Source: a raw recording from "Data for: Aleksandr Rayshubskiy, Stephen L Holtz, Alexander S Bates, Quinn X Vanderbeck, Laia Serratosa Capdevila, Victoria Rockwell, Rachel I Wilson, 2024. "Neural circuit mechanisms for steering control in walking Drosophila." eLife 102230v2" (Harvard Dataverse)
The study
The paper concerns neural control of steering in walking Drosophila. This deposit holds 177 two-photon trials of the central complex, from four experimental and four control flies. Names suggest GCaMP6f (brighter when calcium rises) in E-PG compass neurons and the ATP-gated channel P2X2 in P-EN1 neurons; controls apparently lack the P-EN1 driver.

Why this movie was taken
It is one trial of many, apparently made to image E-PG neurons while puffs (presumably ATP) are meant to activate P-EN1; it was not chosen for its content. The living fly is inferred to be tethered on a ball; walking is not shown. Top: green, inferred GCaMP6f; magenta, red detector, source unknown. Bottom: green dF/F of the same field, black-red-yellow-white for 0 to 2.6, relative to each pixel's 20th percentile. Inferred puffs at 13.4, 32.3, 41.0, 48.0 and 59.1 s; substance, dose and site unrecorded. 250 frames, 0.2421 s apart, 0 to 60.5 s. Each frame averages 3 volumes of 16 planes, so depths overlap. Smoothed, no motion correction: brain movement can alter dF/F. Neuropil unnamed (possibly ellipsoid body seen obliquely); orientation and scale unknown.

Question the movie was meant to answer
Does the green signal change in level or position over the trial, and does any change relate to the puff times?

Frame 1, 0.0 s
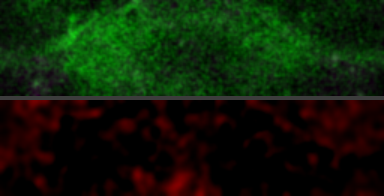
E-PG neurons are the fly's compass cells. Other work shows that each has its dendrites in one wedge of the ring-shaped ellipsoid body and sends its axon to the protocerebral bridge and gall, and that recurrent excitation balanced by broad inhibition holds the population to a single bump of activity tracking heading. P-EN1 neurons take input from E-PGs in the bridge and project back to the ring shifted by about one wedge, so during a turn the more active side pushes the bump around. If P-EN1 cells here carry P2X2, puffed ATP should open its cation channels and depolarise them, and E-PG calcium would show whether the bump is driven, moved or disrupted. The driver and the puffed substance are inferred.

More than 13 s before the first puff, the E-PG neuropil seems quiet, with no clear bump. GCaMP outlines an arch, two broad flanks around a dimmer centre, perhaps the ring seen obliquely. One flank is brighter, yet both lie near their own baseline in dF/F, so the asymmetry probably reflects expression or arbor density more than firing. A weak rise at the arch's open edge, between the flanks, might be modest activity; the faint patches in dim surrounding tissue are probably noise.

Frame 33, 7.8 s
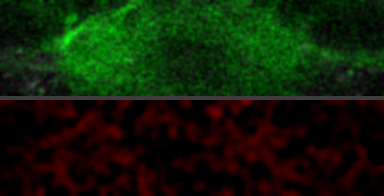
The E-PG population briefly forms a small bump in the brighter flank and then falls back to weak activity; with the first puff still more than 5 s away, this is spontaneous. By 0.5 s a compact patch fills the lower part of that flank, and by 0.7 s it peaks at a dF/F near 0.9 while raw GCaMP there brightens by about a fifth. It spreads toward the arch's open edge at 1.0 s and is nearly gone by 1.5 s, so the faint edge signal at 0 s may have been its start. A brief turn or a moment of walking could do this. The outlined processes barely move while it happens, so brain movement explains it poorly.

From 1.7 to 6.6 s the brighter flank stays only slightly above its own baseline, near the pixel noise, and by 7.8 s the faint signal is spread about equally over both flanks. A low, broad bump resting there and then weakening is possible, but no peak can be followed from one flank to the other. At 6.6 s dF/F traces the outer border of the other flank and the process leaving it, as a small brain shift would.

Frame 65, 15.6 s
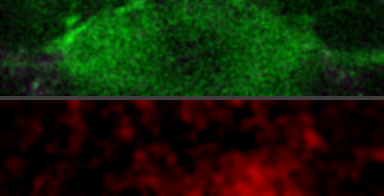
The E-PG population now forms a clear calcium bump, and within half a second of the 13.4 s puff that bump jumps into the dimmer flank. Before the puff it already wanders: it builds in the dimmer flank from about 9 s, peaks there at 10.4 s at a dF/F near 1, then by 11.7 s sits at the arch's open edge toward the brighter flank, where it stays until the puff. This is probably a heading update, with one group of wedges silenced as another takes over. A brief sideways brain shift coincides with 9.0 and 10.4 s, but the patch is also present in the steadier frames at 10.2 and 10.7 s.

Just before the puff the dimmer flank is silent. At 13.6 s it begins to rise beside the open edge, and by 13.8 to 14.1 s that patch is the strongest in the field, at a dF/F near 1.5, with raw GCaMP there more than doubled and no brain shift. P-EN1 drive is a good candidate, since the rise starts in the first frame after the puff and is larger and faster than the earlier spontaneous one; a turn at that moment cannot be excluded from one event. The old site stays active alongside it, so for about half a second the bump spans both places. The surge fades to about a third by 14.6 s and persists weakly in the dimmer flank at 15.6 s.

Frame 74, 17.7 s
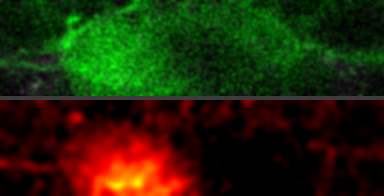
The E-PG bump leaves the dimmer flank, returns across the open edge to where it was before the puff, and goes on into the brighter flank, strengthening as it goes. It is weak and broad on the dimmer flank's side at 15.6 s, spreads along the edge by 16.0 s, sharpens near the middle by 16.3 s, and fills much of the brighter flank by 17.7 s, peaking at a dF/F somewhat below 2. Passing through intermediate positions suggests that neighbouring wedges are recruited in turn, while the trailing side falls to baseline, as broad inhibition would predict. Raw GCaMP brightens with it, so this flank now adds real activity to its higher resting signal.

The displacement that followed the puff therefore lasted only 2 to 3 s. A corrective turn, or sensory input pulling the bump back to the fly's actual heading, could explain the return, and an ordinary turn could carry it further. Direct puff drive is less likely here, because this movement starts over 2 s after the puff and runs away from the place the puff favoured. Slight brain movement may explain the outlined process beside this flank, but not the travelling peak. Activity cut off at the field edge could make the initial strengthening look larger.

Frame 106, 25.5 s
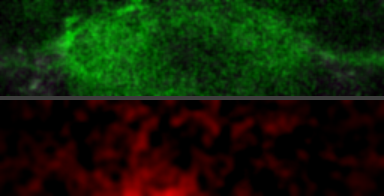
The E-PG bump collapses within about 1.3 s and then persists only as weak activity in roughly the same place. The dF/F peak in the brighter flank falls by more than half by 19.0 s and fades further by 20.4 s, as raw GCaMP dims there, leaving a faint remnant at the arch's open edge. No comparable peak appears elsewhere, so the bump mainly lost amplitude rather than jumping, although it could have slid partly beyond the field edge. In other work, bump amplitude tends to fall when a fly stops moving or turning while the heading is retained; that is a plausible guess here.

At 22.8 s almost no bump can be resolved, and the outlined processes suggest a small brain shift. Weak activity then gathers near the middle of the open edge at 24.3 s and extends toward the brighter flank by 25.5 s. No puff falls in this interval, so the strong activity at 17.7 s was a brief episode, not a lasting state.

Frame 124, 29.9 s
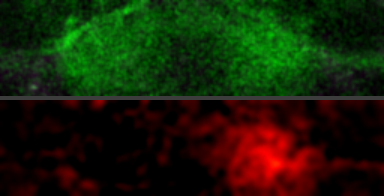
The E-PG population rebuilds its bump in the dimmer flank, opposite where the weak activity had lingered, so the low-amplitude state was reversible. Activity stays weak at the open edge on the brighter flank's side until 27.0 s, when a faint band also reaches toward the dimmer flank. By 27.7 s the remnant is gone and the dimmer flank begins to rise. The handover could be a slide along neighbouring wedges or one site fading as another grows; the signal is too weak to tell.

The new bump first strengthens near the open edge at 28.4 to 29.2 s, then moves deeper into the flank by 29.9 s, peaking at a dF/F near 1. Raw GCaMP brightens there while the opposite flank stays near baseline, consistent with local excitation and broad inhibition. A turn is the likely cause. The shift precedes the 32.3 s puff by more than 2 s and follows the last by about 14 s, so it is probably spontaneous. The faint rise along the process leaving this flank could be E-PG calcium or slight brain movement.

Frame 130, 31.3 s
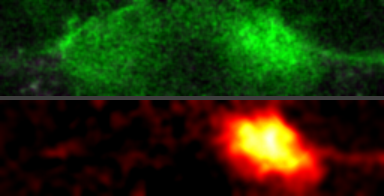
The E-PG bump stays in the dimmer flank and grows into the strongest activity so far, about 1 s before the 32.3 s puff and 18 s after the last. Its calcium climbs in two steps: peak dF/F rises from about 1 to above 1.5 by 30.4 s, holds until 30.9 s, then jumps to near 2.5 by 31.3 s. Raw GCaMP now makes this flank the brighter one, while the opposite flank stays near baseline.

The bump also moves slightly: activity retreats from the arch's open edge and concentrates deeper in the flank, elongating toward its outer side. Recurrent excitation probably raises firing in a limited set of wedges while broad inhibition silences the rest; faster turning or walking is a plausible cause. A small depth shift could add to the last jump, but not readily to the whole rise. The exiting process rises faintly too, perhaps E-PG axonal calcium. Any puff response must therefore be judged against an already strong, changing bump.

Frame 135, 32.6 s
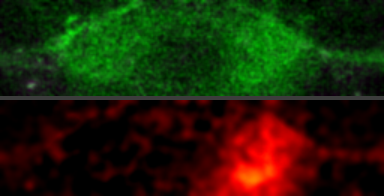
The E-PG bump, held at full strength until 31.8 s, loses its grip on the middle of the dimmer flank, and just after the 32.3 s puff weaker activity appears nearer the arch's open edge. Peak dF/F eases slightly by 32.1 s, before the puff, and roughly halves by 32.3 s. By 32.6 s the strongest patch, near 1.2, lies by the open edge, where raw GCaMP has brightened. These are two separable steps: the original group was already falling silent, probably because the fly slowed or began to turn, and only then are neighbouring wedges recruited, with residual calcium making the old site fade gradually.

P-EN1 drive can explain the second step but not the first. The edge begins to rise in the first frame after the puff, as it did after the 13.4 s puff, and in the same part of this flank. The exiting process brightens and sharpens at 32.1 s, so a small brain shift may contribute to the early drop. The opposite flank shows no clear bump, arguing against broad E-PG excitation so far.

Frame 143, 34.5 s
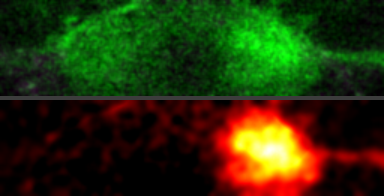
The E-PG population surges beside the arch's open edge about 0.5 s after the 32.3 s puff, then the bump returns to the middle of the dimmer flank within about 2 s. Peak dF/F there jumps from near 1.2 to the display limit by 32.8 to 33.0 s, with raw GCaMP brightening, so the takeover suggested at 32.6 s was real. It repeats the response to the 13.4 s puff in place and delay, but is about twice as large. P-EN1 drive onto these wedges fits both; the stronger bump already in this flank, or a better-delivered puff, might explain the difference in size.

The displaced bump fades to about 1.5 by 33.8 s, then the middle of the flank recovers to about 2 by 34.3 s and near 2.5 by 34.5 s, while the edge weakens. A waning P-EN1 drive, or a corrective turn, could restore the earlier heading position, as happened after the first puff. A spot at the flank's outer corner and the exiting process brighten and fade with the surge while the brain hardly moves, so both probably carry E-PG neurite calcium. Part of the fade may be a slide beyond the field. The opposite flank stays near baseline, consistent with one bump under broad inhibition.

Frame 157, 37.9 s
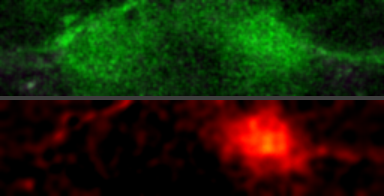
The E-PG bump consolidates in the middle of the dimmer flank, holds very strong activity for about 2 s, then collapses. Activity left at the arch's open edge fades by 35.7 s while the core exceeds the display limit of 2.6 from about 35.0 to 36.9 s, completing the return from its displaced position. Recurrent excitation probably sustains this compact group while inhibition silences its neighbours. This is the strongest and longest episode so far, and it lies deeper in the flank than the surges that followed the puffs.

Peak dF/F then falls to near 1.8 by 37.4 s and about 1.2 by 37.9 s, with raw GCaMP dimming and no rival peak appearing. The remnant is still centred in the flank, so the bump has lost amplitude without yet visibly moving, perhaps because the fly slows or stops turning. Outlined processes along the opposite flank mark a brief brain shift at about 37.2 to 37.4 s that may exaggerate the drop. The exiting process brightens with the bump, favouring some axonal calcium. The collapse comes over 4 s after the last puff and before the 41.0 s one, so neither readily explains it.

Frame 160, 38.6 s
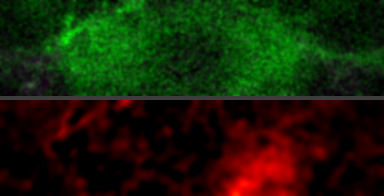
The E-PG bump leaves the middle of the dimmer flank and slides toward the arch's open edge as the collapse continues. Peak dF/F falls from about 1.2 to below 1 by 38.1 s while still centred in the flank. By 38.4 s the weak activity has spread toward the edge, and by 38.6 s it is strongest there, near 1, on the side facing the opposite flank, with raw GCaMP brightening slightly. Neighbouring wedges are probably being recruited as the original group falls silent, as in a turn, with low amplitude throughout.

The bordering processes shift only slightly, too little to explain this displacement, though the field edge may hide part of the bump. With no puff for over 5 s, this shows what a spontaneous move from the core to the edge looks like. Its direction resembles the change at 32.3 to 32.8 s, but that one took the edge to more than twice this level within about half a second, so the spontaneous move does not account for the surge after the puff.

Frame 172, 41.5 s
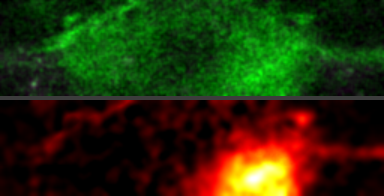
The E-PG bump first drifts to the middle of the arch's open edge, then returns weakly to the dimmer flank and surges there just after the 41.0 s puff. By 39.1 s the flank's core is near baseline and activity lies along the edge, peaking between 1 and 1.3 from 39.4 to 40.1 s. By 40.3 to 40.6 s it is back in the flank, so the puff did not cause the return. It stays below 1 at 41.1 s, then reaches about 2.5 by 41.5 s, with raw GCaMP brightening strongly.

This is the third puff in three to be followed within about 0.5 s by a surge in the open-edge part of this flank. The bump was elsewhere at 13.4 s, deeper in the flank at 32.3 s and weakly present at the site now, so P-EN1 drive onto a preferred set of wedges explains the series better than a turn, which would move the bump relative to its starting place. The strong spontaneous activity of 31.3 and 35 to 37 s lay deeper in the flank and built more gradually. The spot at the flank's outer corner and the exiting process rise with the surge, while the brain stays nearly still. The opposite flank stays near baseline, so the excitation is local.

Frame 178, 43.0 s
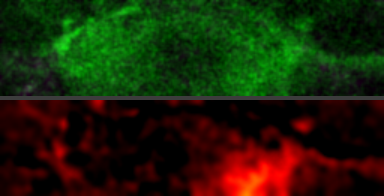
The E-PG surge peaks about 0.8 to 1 s after the 41.0 s puff, then fades without crossing to the other flank. The bump's core exceeds the display limit at 41.8 to 42.0 s and spreads toward the flank's outer side, so more neurites join the active group. Peak dF/F then falls to near 2 by 42.5 s and about 1.3 by 43.0 s, as raw GCaMP dims and the remnant stays near the arch's open edge.

A brief P-EN1 drive would fit this rise and fall, which repeats the surge after the 32.3 s puff in place, height and delay. The decay alone is not diagnostic, since the spontaneous episode ending at 37.9 s fell about as fast; what differs is that it lay deeper in the flank and held its peak for about 2 s. The outer-corner spot and exiting process brighten and fade with the bump, consistent with E-PG calcium in neurites. By 42.8 s the outlined borders of both flanks show a clear brain shift, the largest so far, which makes that frame unreliable and may exaggerate the decline.

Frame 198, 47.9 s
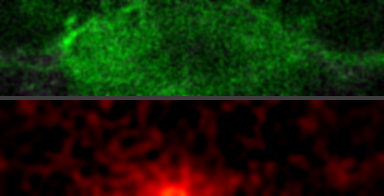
The E-PG bump lingers weakly in the dimmer flank for about 3 s, briefly strengthens there, then moves to the middle of the arch's open edge. Peak dF/F in the flank falls to near 1 by 43.7 s and about half that by 45.4 s, but the patch stays in place through 46.2 s. This supports a low-amplitude bump that keeps its position, perhaps while the fly is still or turning little. At 46.4 to 46.9 s it recovers to just above 1 in the flank, the largest rise at this site without a recent puff, but only about a third as strong as the surge after the 41.0 s puff.

The bump then moves abruptly: by 47.1 s activity stretches along the edge from the flank to the middle, and by 47.9 s it is a compact peak a little above 1, with raw GCaMP brightening locally and the flank near baseline. That bridging stage suggests neighbouring wedges being recruited while the old group is silenced; the rise just before it may mark the onset of walking or a turn. The field edge may hide part of the bump, and brain movement explains little. The move begins about 6 s after the 41.0 s puff and before the 48.0 s one, so it is probably spontaneous.

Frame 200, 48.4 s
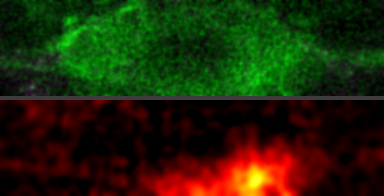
The E-PG population abruptly becomes strongly active in the dimmer flank about 0.4 s after the 48.0 s puff. At 48.1 s the bump is still at the middle of the arch's open edge, near or slightly below 1 in dF/F, with only a faint rise toward that flank. By 48.4 s the flank beside the edge reaches about 1.8 and raw GCaMP brightens broadly there, while activity persists at the old site.

This is the fourth consecutive puff followed within about 0.5 s by a jump in this flank. Here, as at 13.4 s, the flank was near baseline and the bump sat at the middle of the edge, so a puff can recruit these wedges without a bump to amplify. P-EN1 drive onto a preferred set of E-PG wedges is the more likely cause, with inhibition and calcium decay yet to clear the old site. A spontaneous turn remains possible for any single event, but would have to coincide with every puff. The borders of both flanks stay almost still, so brain movement does not explain the rise.

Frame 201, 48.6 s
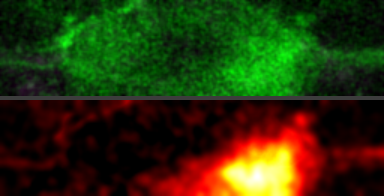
The E-PG surge takes over the dimmer flank about 0.6 s after the 48.0 s puff, while the old site at the middle of the arch's open edge only begins to fade. Within one frame the peak dF/F climbs from about 1.8 to near the 2.6 display limit. Strong activity, confined to a small spot at 48.4 s, now fills much of the flank from the open edge inward and toward its outer side, with raw GCaMP brightening throughout. Additional wedges are probably being recruited. The old site has lost only about a third of its pre-puff signal, so inhibition may have cut firing there while its calcium clears more slowly, or the driven patch may have been added to a bump not yet suppressed.

The timing and spread resemble the response after the 41.0 s puff, strengthening the case for P-EN1 drive favouring this flank, though a fast turn could still do this. The outer-corner spot and exiting process rise too, consistent with E-PG calcium in neurites. Thin outlines along the opposite flank's border and its process suggest a very slight brain shift, but that flank's interior stays near baseline, so excitation remains one-sided.

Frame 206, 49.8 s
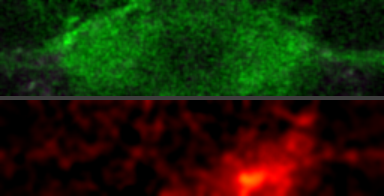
The E-PG surge crests about 0.8 to 1.1 s after the 48.0 s puff, then fades quickly without giving up its new position. The bump's core in the dimmer flank exceeds the display limit at 48.8 to 49.1 s. Peak dF/F then falls to about 1.8 by 49.3 s and near 1.3 by 49.6 to 49.8 s, with raw GCaMP dimming. A drop this fast probably means that firing falls sharply, leaving GCaMP6f to decay.

The crest and decay closely match those after the 41.0 s puff, supporting a brief P-EN1 drive, although spontaneous episodes have decayed similarly. Activity shrinks to a remnant near the arch's open edge, while the pre-puff site at the edge's middle stays near baseline. The shift thus outlasts the surge so far, perhaps because recurrent excitation holds the new position.

The exiting process brightens and fades with the bump, consistent with E-PG axonal calcium. The opposite flank's interior stays near baseline, so brain movement explains little.

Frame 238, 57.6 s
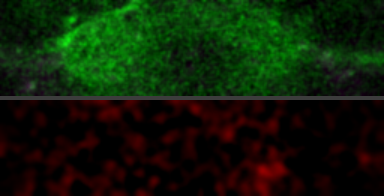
The E-PG bump keeps its post-puff place in the dimmer flank for several seconds, then sinks to its lowest level since the 48.0 s puff. Peak dF/F falls from near 1.3 to below 1 by 51.0 s, as activity lies deeper in the flank. The flank is still active at 52.5 s, but a clear brain shift then outlines both flanks and produces an isolated spot at the brighter flank's process, so that frame's apparent recovery is unreliable.

By 53.2 to 53.7 s weak activity lies along the arch's open edge, strongest near its middle, close to the pre-puff site. By 54.9 to 55.4 s it is faint in the dimmer flank again, where a small patch near 0.6 remains at 57.6 s. The new position therefore outlasted the surge by a few seconds but was probably not fixed. The visit to the old site could be a slow version of the returns seen after the 13.4 and 32.3 s puffs, but small heading changes could equally explain it. Low amplitude may reflect a still fly.

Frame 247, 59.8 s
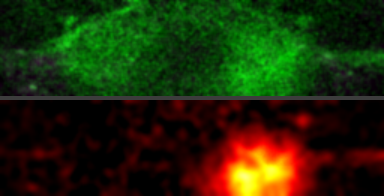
The E-PG population surges in the dimmer flank again, within about 0.7 s of the 59.1 s puff. Until 59.0 s the bump is barely above noise there, gathering slightly from 58.8 s. At 59.3 s a broad patch near the arch's open edge reaches only about 0.7 in dF/F, but by 59.8 s it is near 2.4 and fills much of the flank, with raw GCaMP brightening strongly.

All five puffs have now been followed by a fast rise in the same open-edge part of this flank, from strong, weak, displaced and nearly silent starting bumps. A turn would move the bump relative to where it was, so this repeated endpoint fits P-EN1 drive onto a preferred set of wedges better. The slight earlier gathering keeps this single event from being perfectly clean, but away from the puffs no rise at this site was even half as large as the last four. The strong spontaneous activity lay deeper in the flank.

The exiting process and outer-corner spot rise too, probably as E-PG neurite calcium. The opposite flank stays near baseline, consistent with broad inhibition.

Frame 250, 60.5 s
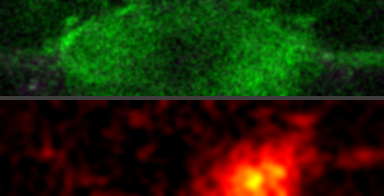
The E-PG surge crests in the dimmer flank about 0.9 s after the 59.1 s puff, then begins to fade in place as the trial ends. At 60.0 s the bump is at its widest and its core reaches the display limit; peak dF/F then eases to near 2.3 at 60.3 s and about 2 at 60.5 s, with raw GCaMP dimming. E-PG firing has probably dropped, leaving calcium and GCaMP6f to decay. The crest falls within about a frame of the delay seen after every earlier puff, which supports a brief P-EN1 drive with fixed timing, now from a near-silent start.

The outer-corner spot and exiting process stay raised after the core begins to fall, perhaps slower-clearing neurite calcium. The brain hardly moves, so the decline is probably real, and the opposite flank's interior shows no bump.

Timing alone cannot show that P-EN1 cells carry the effect. In one control trial without the P-EN1 driver, the E-PG bump surges as strongly by itself but not in step with the puffs, so P-EN1 cells are the likely route, with only one control fly compared.

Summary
E-PG compass neurons represent heading as a single calcium bump; in other work, local recurrent excitation and broad inhibition sustain it and P-EN1 neurons shift it (PMC5440168). Here a brief bump in the brighter flank (0.7 s) gave way to near quiet. A bump then formed in the dimmer flank (10.4 s) and moved to the middle of the arch's open edge. Within half a second of the 13.4 s puff it jumped into the dimmer flank's open-edge part, then returned and ran on into the brighter flank (17.7 s), where it faded. It rebuilt spontaneously, deep in the dimmer flank, and was very strong by 31.3 s.

The 32.3, 41.0, 48.0 and 59.1 s puffs were each followed by a larger surge in that open-edge part, cresting within about a second. Between puffs the bump returned to the deep core (strongest at 35 to 37 s) or wandered weakly between flank and edge. Mostly one region was strongly active at a time. Turning probably explains some movement, but walking is not shown and the field may cut off part of the ring.

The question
Yes. E-PG calcium changes in both level and position, in dF/F and raw GCaMP, and the largest changes at one site follow the puffs. All five puffs were followed by a rise starting within about half a second: dF/F reached about 1.5 after the first and about 2.5 or above after the others. Away from puffs that site never rose half as far as after the last four. The brain hardly moved during these surges. At 13.4 and 48.0 s activity arrives from the middle of the edge; at 59.1 s it starts from near silence.

Strong spontaneous activity does occur, at 31.3 and 35 to 37 s, but deeper in the flank. The drop in that core began just before the 32.3 s puff, so only the surge beside it fits the puff. In another trial of this fly, and one trial each of two other P-EN1 flies, most or all puffs were also followed by a rise at one repeated place. In one control trial without the P-EN1 driver, the bump surged to similar levels by itself and showed no consistent change after seven puffs, although one surge happened to follow the 46.0 s puff. This supports P-EN1 dependence, from a single control fly.

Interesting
First, surges after puffs end in the same place from different starting positions. A puff at a fixed site may excite one set of P-EN1 neurons projecting to particular wedges, setting a position rather than adding a rotation. Fairly sure of the pattern, moderately of the cause; vary puff site and starting bump position, and compare more driverless controls.

Second, the imposed position seems temporary. The bump was back near its earlier place by about 3 s after the 13.4 s puff and 2 s after the 32.3 s puff, and weak activity visited the old site about 5 s after the 48.0 s puff. Corrective turning, or sensory input that still signals the true heading, could restore it. Moderate to low confidence, from three episodes; record ball rotation and repeat in darkness and with a visual landmark.

Third, bump strength and position seem partly separable: the bump faded largely in place after 17.7 s and lingered weakly from 43.7 to 46.2 s. Bump amplitude varies with turning speed in other work (PMC5440168), so walking state may scale its gain while heading is retained. Moderately sure, as weak peaks are noisy and the field is cropped; image the whole ring with motion correction.

